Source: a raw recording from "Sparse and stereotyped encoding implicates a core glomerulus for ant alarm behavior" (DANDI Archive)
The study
The authors image odour-evoked calcium signals in the antennal lobe, the first smell centre of the brain, in living clonal raider ants (Ooceraea biroi). They ask how alarm pheromones are represented across its glomeruli and how alike this is between individuals.

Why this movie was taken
It is one of many recordings in which ants received an alarm pheromone, a general odorant or paraffin oil (negative control). Here a worker, 97-104 days into adulthood, gets 48% 6-methyl-5-hepten-2-one, an alarm pheromone, from 2.3 to 7.3 s. Olfactory sensory neurons express GCaMP6s (ObirOrco-QF2, 15xQUAS-GCaMP6s; ie1-DsRed also present), which brightens as calcium rises; their axons end in the glomeruli. Right antennal lobe, two-photon; up is lateral and right anterior, but the picture may be rotated or mirrored. Left: fluorescence, dim planes brightened. Right: largest rise over the first two volumes, black 0% or less to white +150%; falls are not shown. Each frame projects 8 of 33 planes (35-140 µm deep, 15 µm apart), so depth is lost. 40 volumes, about 1.2 s apart, 0 to 47.18 s; 0.385 µm per pixel. Sideways shifts were corrected; depth drift and bleaching were not, and movement can cause speckle, patches or bright edges at right. Nobody chose this recording for its content.

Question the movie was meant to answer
Does fluorescence in the antennal lobe change around the odour pulse, and if so where, when and for how long?

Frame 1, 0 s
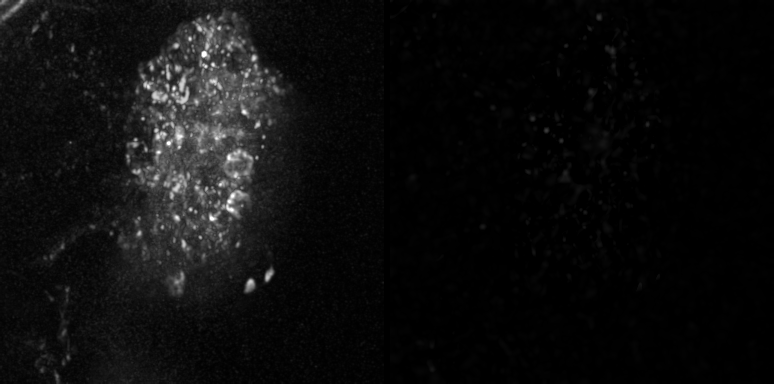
The antennal lobe is at rest here, about two seconds before the alarm pheromone arrives. Olfactory sensory neurons have their cell bodies in the antenna and send axons into this lobe, where they end in glomeruli, small knots of synapses with projection neurons and local interneurons. In insects generally, neurons expressing the same odorant receptor converge on one glomerulus, so an odour becomes a pattern of active glomeruli; clonal raider ants have around 500. Odorant binding opens the receptor-Orco channel, spikes travel to the terminals, and calcium enters there to drive transmitter release. GCaMP6s reports that calcium, so this movie reads the input to the lobe and not directly its output.

The resting terminals already carry enough indicator fluorescence to outline the lobe, with many puncta, probably axon varicosities or bundles, and a few ring-like profiles near one edge that fit glomeruli with axons ending mainly in their outer shell. The two compact bright bodies beyond the lobe cannot be identified from this frame.

The rise map is nearly empty, with only faint scattered specks. Because this volume helps define the baseline, that is expected and does not prove silence; the specks are probably noise or slight movement. The test is whether 6-methyl-5-hepten-2-one raises calcium in few glomeruli or many.

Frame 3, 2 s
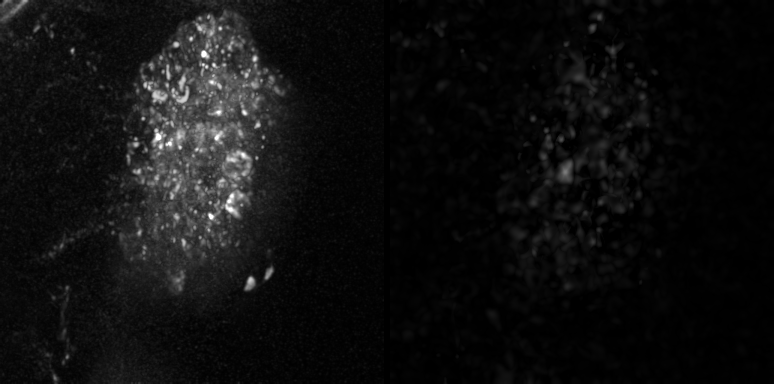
The pheromone valve has only just opened, and the receptor axons show no clear odour response yet. This is the first volume outside the baseline pair, so noise and small shifts can now appear more freely than before. Faint, patchy rises are scattered across the whole lobe after a nearly empty map at 1 s, with one compact, stronger patch in its middle, roughly the size of a small glomerulus.

That patch could be one receptor type's terminals filling with calcium, since transduction and spike conduction take well under a second once odour reaches the antenna. The delivery line makes this too early, though. In published work on this ant line, volumes 1 to 5 served as baseline because responses had typically not yet appeared (PMC11265976). Tissue movement in depth is more likely: the punctate pattern and the ring-like profiles have changed in the raw fluorescence too, and the patch rises together with speckle across the lobe. A real response should appear somewhat later and change independently of that speckle.

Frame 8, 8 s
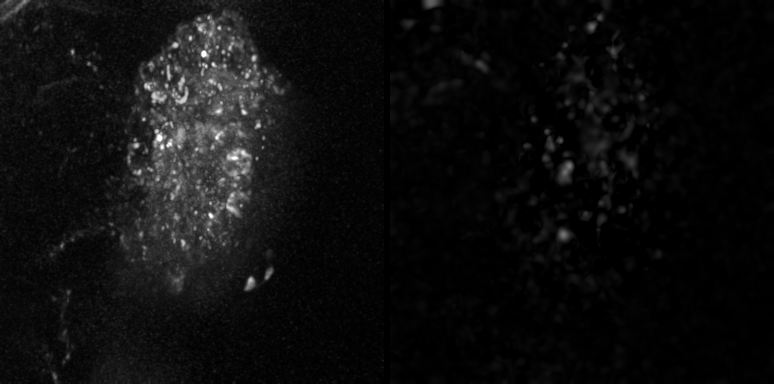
Most receptor axons still show no clear calcium rise across the pheromone pulse, but one small site brightens during it, which would fit sparse input. This compact spot, between the mid-lobe patch and the end of the lobe near the two bright bodies, was not distinct at 2 s. It emerges at 4 s, gains nearly 40% in raw fluorescence by 6 s, and is still raised at 8 s, just after the odour ended. Terminals sharing a receptor could take up calcium like this, with calcium clearance and GCaMP6s decay carrying the signal past offset. In this species alarm pheromones typically drive only a few of the roughly 500 glomeruli (PMC11265976), so one small site is a plausible size for a response.

The mid-lobe patch is a poorer candidate. It has been raised since 2 s without growing steadily, and it dips and recovers in step with the diffuse speckle and with a site at the far tip of the lobe. The bodies outside the lobe flare weakly at 4 s and strongly at 7 s, when the patch dips, so the tissue is moving. The spot stays high at 7 s while the patch falls, so that movement does not simply explain both. Decay back to baseline would favour odour-driven input.

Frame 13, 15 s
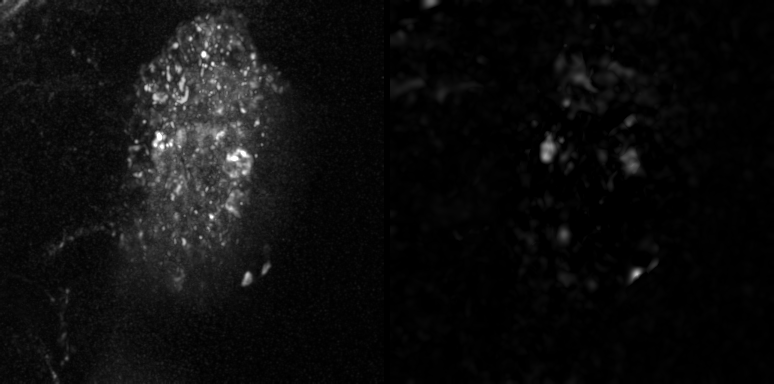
A single glomerulus-like unit now appears to take up calcium: the ring-like profile near one edge, probably a glomerulus with terminals in its shell, gains about 25-30% in raw fluorescence between 8 and 10 s and stays bright to 15 s. The tissue around it hardly changes, the second ring beside it dims overall, and the two bodies outside the lobe are quiet at both times, so the rise falls between movements.

A start 2 to 3 s after the valve closes is not too late. Published trials in this ant line took the response peak from volumes 9 to 14 (PMC11265976), about 10-16 s at this pace, and in another ant given this pheromone a similarly placed site brightened in the same volume. Odour-driven input is therefore the better reading, although the ring had also dipped for one volume at 5 s, so movement can alter it.

A cluster of bright puncta on the opposite side follows at 12 s and strengthens by 13 s, also within the response window. Here movement is harder to exclude: the bodies flare from 11 s, while the mid-lobe patch and much of the scattered speckle fade together. The spot that appeared during odour has lost about a third of its signal by 15 s, a partial recovery.

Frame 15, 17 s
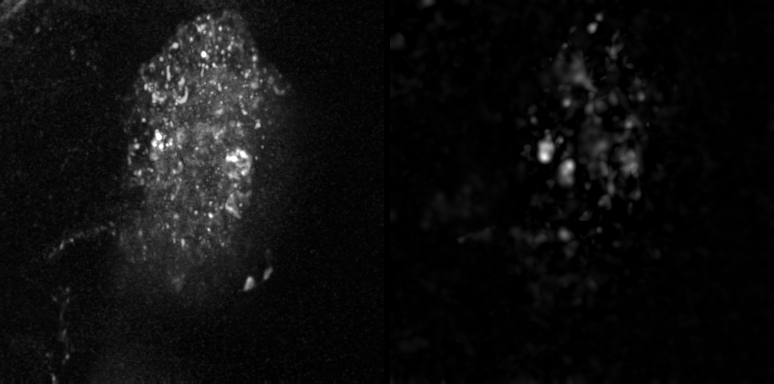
The receptor axons show no new odour-timed event here. Instead the tissue has probably moved back toward an earlier position. At 16 s, about 9 s after the pheromone ended, a compact patch reappears beside the puncta cluster, apparently the mid-lobe patch that faded at 11 s. Diffuse speckle returns across the lobe in the same volume, just as the flare of the two bodies beyond it disappears and they shift slightly. The patch and the bodies also traded off at 7 s and 11 s, and calcium in one set of terminals would have no obvious reason to alternate with structures outside the lobe. That strengthens the case for movement at the patch.

The ring-like profile and the spot that appeared during odour stay raised through this switch, so the same back-and-forth shift does not easily explain them, although slow depth drift could. The puncta cluster also stays raised and climbs to its brightest yet at 17 s, as the patch returns, so part of its gain may be shared movement. Signals that outlast the pulse by 10 s do not argue against an odour response: in another recording of this ant, with 4-methyl-3-heptanone, two compact sites that brightened by 6 s took more than 10 s from their peaks to fall by half.

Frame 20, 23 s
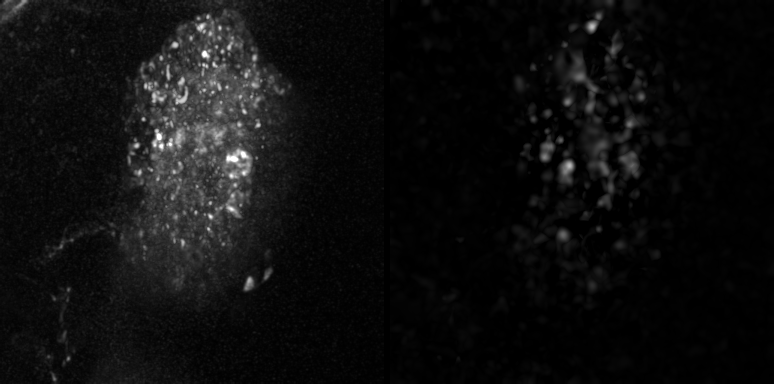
The ring-like glomerulus reaches its highest fluorescence and begins to decline, the nearest thing so far to one receptor type's response running its course. Its raw signal peaks at 18 s, about 45% above the start, and slips to about 30% by 23 s, while the tissue around it hardly changes. Slow calcium clearance or lingering odour could give that shape. The peak itself needs care: at 18 s the mid-lobe patch and most of the diffuse speckle weaken abruptly just as the ring brightens, and both recover over the next 5 s as it slips back. Depth movement therefore probably adds to the ring's signal, although the ring was already bright before this exchange.

The puncta cluster drops by more than half at 18 s and, unlike the patch, does not recover by 23 s. That could be calcium clearing after late firing, but so abrupt a fall, in the volume when the patch and speckle also drop, fits a depth shift at least as well. The spot that appeared during odour stays modestly raised and has not completed a return to baseline. Most receptor terminals still show no shared rise and decay.

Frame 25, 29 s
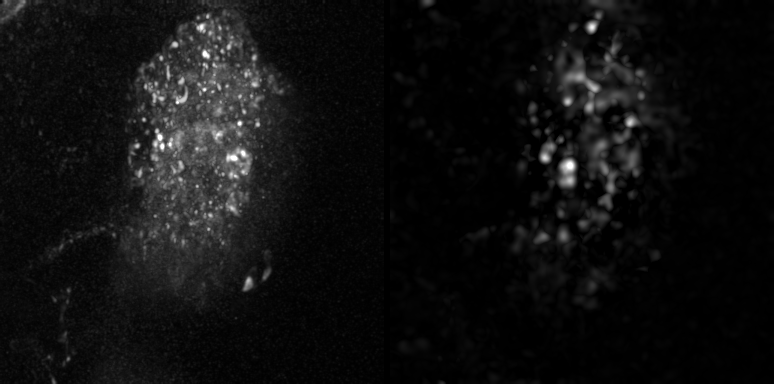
The lobe shows a slow, spreading rise well after the pheromone, rather than receptor terminals recovering from a shared response. From 23 to 29 s the mid-lobe patch strengthens and resolves into two touching lobes, dipping slightly at 28 s and reaching its strongest level at 29 s, about 22 s after offset. A branching, net-like rise beyond the patch, on the side away from the two bodies, brightens over the same period, and the puncta cluster climbs again with the patch.

Receptor axons still firing to lingering odour should tend to lose calcium by now. Drift in depth, bringing some terminals into the sampled planes and others out, explains rise and loss together. It is supported by a beaded process outside the lobe dimming and by faint rises appearing beyond the lobe. Another recording of this ant shows the same net-like pattern, starting too early for the odour and still present after two minutes, which fits displaced anatomy better than a pheromone response.

The ring-like profile goes against this rise, falling to about 15% above its starting fluorescence. This continues a fade from its 18 s peak, as calcium clearance would, though drift could contribute. The spot that appeared during odour is little changed, and a faint neighbour joins it at 25 s.

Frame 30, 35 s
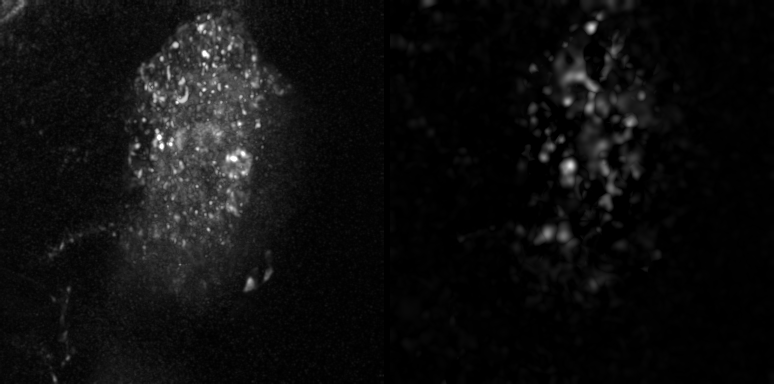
The slow, late rise in the lobe passes its peak and partly recedes, but the receptor terminals still do not return to baseline together. The mid-lobe patch holds through 31 s and is dimmer by 33–35 s, and the puncta cluster fades by about 31 s. The net-like rise beyond the patch largely keeps its shape. The faint rises outside the lobe weaken by 33 s, so the tissue has probably drifted partway back in depth. Calcium clearing from some terminals could also dim the patch, but would not by itself explain the change outside the lobe. The ring-like profile stays about 10-15% above its starting fluorescence.

The sharpest change is beside the spot that appeared during odour. Its neighbour jumps at 35 s, about 28 s after the pheromone ended, gaining roughly 30% in raw fluorescence in one volume, while the spot itself brightens only slightly. The rest of the lobe hardly changes between those volumes, so this is not an obvious tissue jolt. A spontaneous burst in one receptor type's terminals would fit, but one volume cannot separate that from a local shift in depth. Because the jump is in an adjacent structure, it does not show that the spot itself can brighten without the pulse.

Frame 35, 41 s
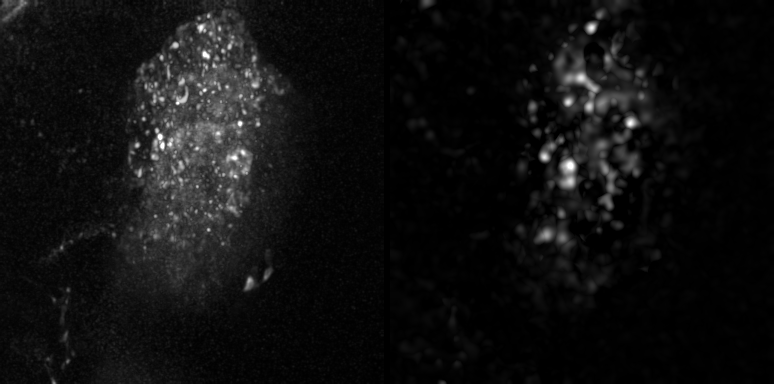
Receptor terminals are mostly drifting further from their starting state rather than recovering, now about 34 s after the pheromone ended. The mid-lobe patch, which had dimmed by 36 s, brightens again at 38 s, and both its touching lobes stay strong through 41 s. The puncta cluster rises again with it, and a broad, diffuse rise spreads beside the net-like one by 40 s. With no new stimulus, a renewed depth shift is the likeliest cause, and faint rises return outside the lobe. Spontaneous firing at the patch remains possible.

The ring-like profile is the exception: its raw fluorescence is back at its starting level by 39-41 s, although the rise map still shows some increase there. That completes a rise and fall, as an odour response should, but slow drift and bleaching could have lowered it too.

The neighbour of the spot that appeared during odour peaks at 36 s, nearly 70% above its starting fluorescence, and falls to a little over 40% by 41 s. A fast rise and slower decay suit a calcium transient, probably spontaneous. The spot itself dims as its neighbour peaks and then stays modestly raised. Small movement between adjacent structures could make such an exchange, but the much larger gain in the neighbour is hard to explain that way alone.

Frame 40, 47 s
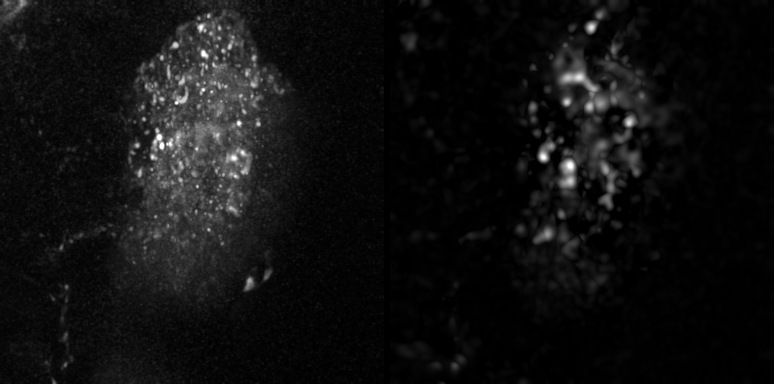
The receptor terminals end the recording, 40 s after the pheromone, without a general return to their starting state. The two-lobed mid-lobe patch and the net-like rise stay strong and keep their shapes from 41 to 47 s, and the puncta cluster brightens further at 42 s and holds, so the large changes have largely settled into a plateau. Terminals held at high calcium by continued firing could do this, but a lasting depth shift explains it more simply, especially as faint rises strengthen outside the lobe near the beaded process. The broad rise beside the net breaks up by 47 s. The spot that appeared during odour fades to about its starting raw fluorescence, while its neighbour stays clearly raised and declines only slowly. The ring-like profile remains at its starting level.

Overall, this movie shows no odour-locked rise and recovery shared across the lobe, and with an alarm pheromone none need be expected. The ring is the best candidate for a receptor-specific response: it brightened from 10 s, peaked at 18 s and recovered by about 39 s. The spot, raised from 4 s, is a weaker one. Neither is proven in moving tissue, and a small response, a drop in calcium, or activity in unshown planes cannot be excluded.

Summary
Olfactory sensory neurons carry odour signals from the antenna to glomeruli, where calcium entering their terminals drives transmitter release; GCaMP6s reports this input to the lobe. At rest (0 s), terminals, bundles and ring-like glomeruli were visible. During the pheromone (2.3–7.3 s), most terminals showed no clear rise. A mid-lobe patch was already raised at 2 s, too early for odour and in step with speckle across the lobe. A small spot emerged at 4 s, gained nearly 40% in raw fluorescence by 6 s, then partly faded. Between 8 and 10 s one ring-like profile brightened by 25–30% while the tissue around it hardly changed; it peaked at 18 s, about 45% above the start, and was back at its starting fluorescence by about 39 s. A puncta cluster brightened from 12 s, dropped at 18 s and later rose and fell with the patch. The patch and a net-like rise strengthened to about 30 s, partly receded by 35 s, and were strong again from 41 to 47 s. Meanwhile the second ring lost its outline and the half of the lobe nearest the two bright bodies lost many puncta. Slow depth drift with smaller back-and-forth movements explains the patch, net and losses best; bleaching may add to the losses.

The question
Partly answered. No rise shared across the lobe followed the odour, but that is normal: alarm pheromones drive only a few of this ant's roughly 500 glomeruli (PMC11265976). The ring is the best candidate for a receptor-specific response. Its delay fits published trials in this ant line, where the response peak was taken from volumes 9 to 14 (PMC11265976), about 10–16 s at this pace. In another ant given this pheromone, a similarly placed site brightened in the same volume, though it may not be the same glomerulus. Against it, the ring also varied with movement, notably at 5 and 18 s. The spot (from 4 s) is weaker: it stayed modestly raised until about 44 s, and did not brighten during or just after the pulse in another recording of this ant with the same pheromone. Weak responses, decreases and events in unshown planes remain possible, so failure to detect odour is not shown.

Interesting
1. Ring-like glomeruli: at 0 s, two profiles near one edge have bright rims and dimmer centres, and only one brightens after the pulse. Receptor axons may end mainly in an outer shell, leaving the core to other neurites. Moderately sure of the shape, less of its meaning or of the response. Test with a high-resolution stack, co-labelling receptor axons, projection neurons and synapses, and with repeated pheromone and paraffin-oil trials.

2. The spot's neighbour jumps at 35–36 s, reaching nearly 70% above its starting fluorescence, then declines slowly, with no new pulse and no obvious jolt of the tissue. This could be spontaneous firing in one receptor type's terminals, or a local depth shift. Low to moderate confidence in firing. Test with faster volumes, a calcium-insensitive reference in the same axons and recordings without odour; firing should change GCaMP6s without changing the reference.

3. A beaded process and two compact bodies lie outside the lobe. The process could be receptor axons running outside glomeruli; the bodies could be labelled cells or autofluorescent tissue. Identity is uncertain. Test by tracing them in full-depth stacks, staining for GCaMP and comparing ants without the transgenes.

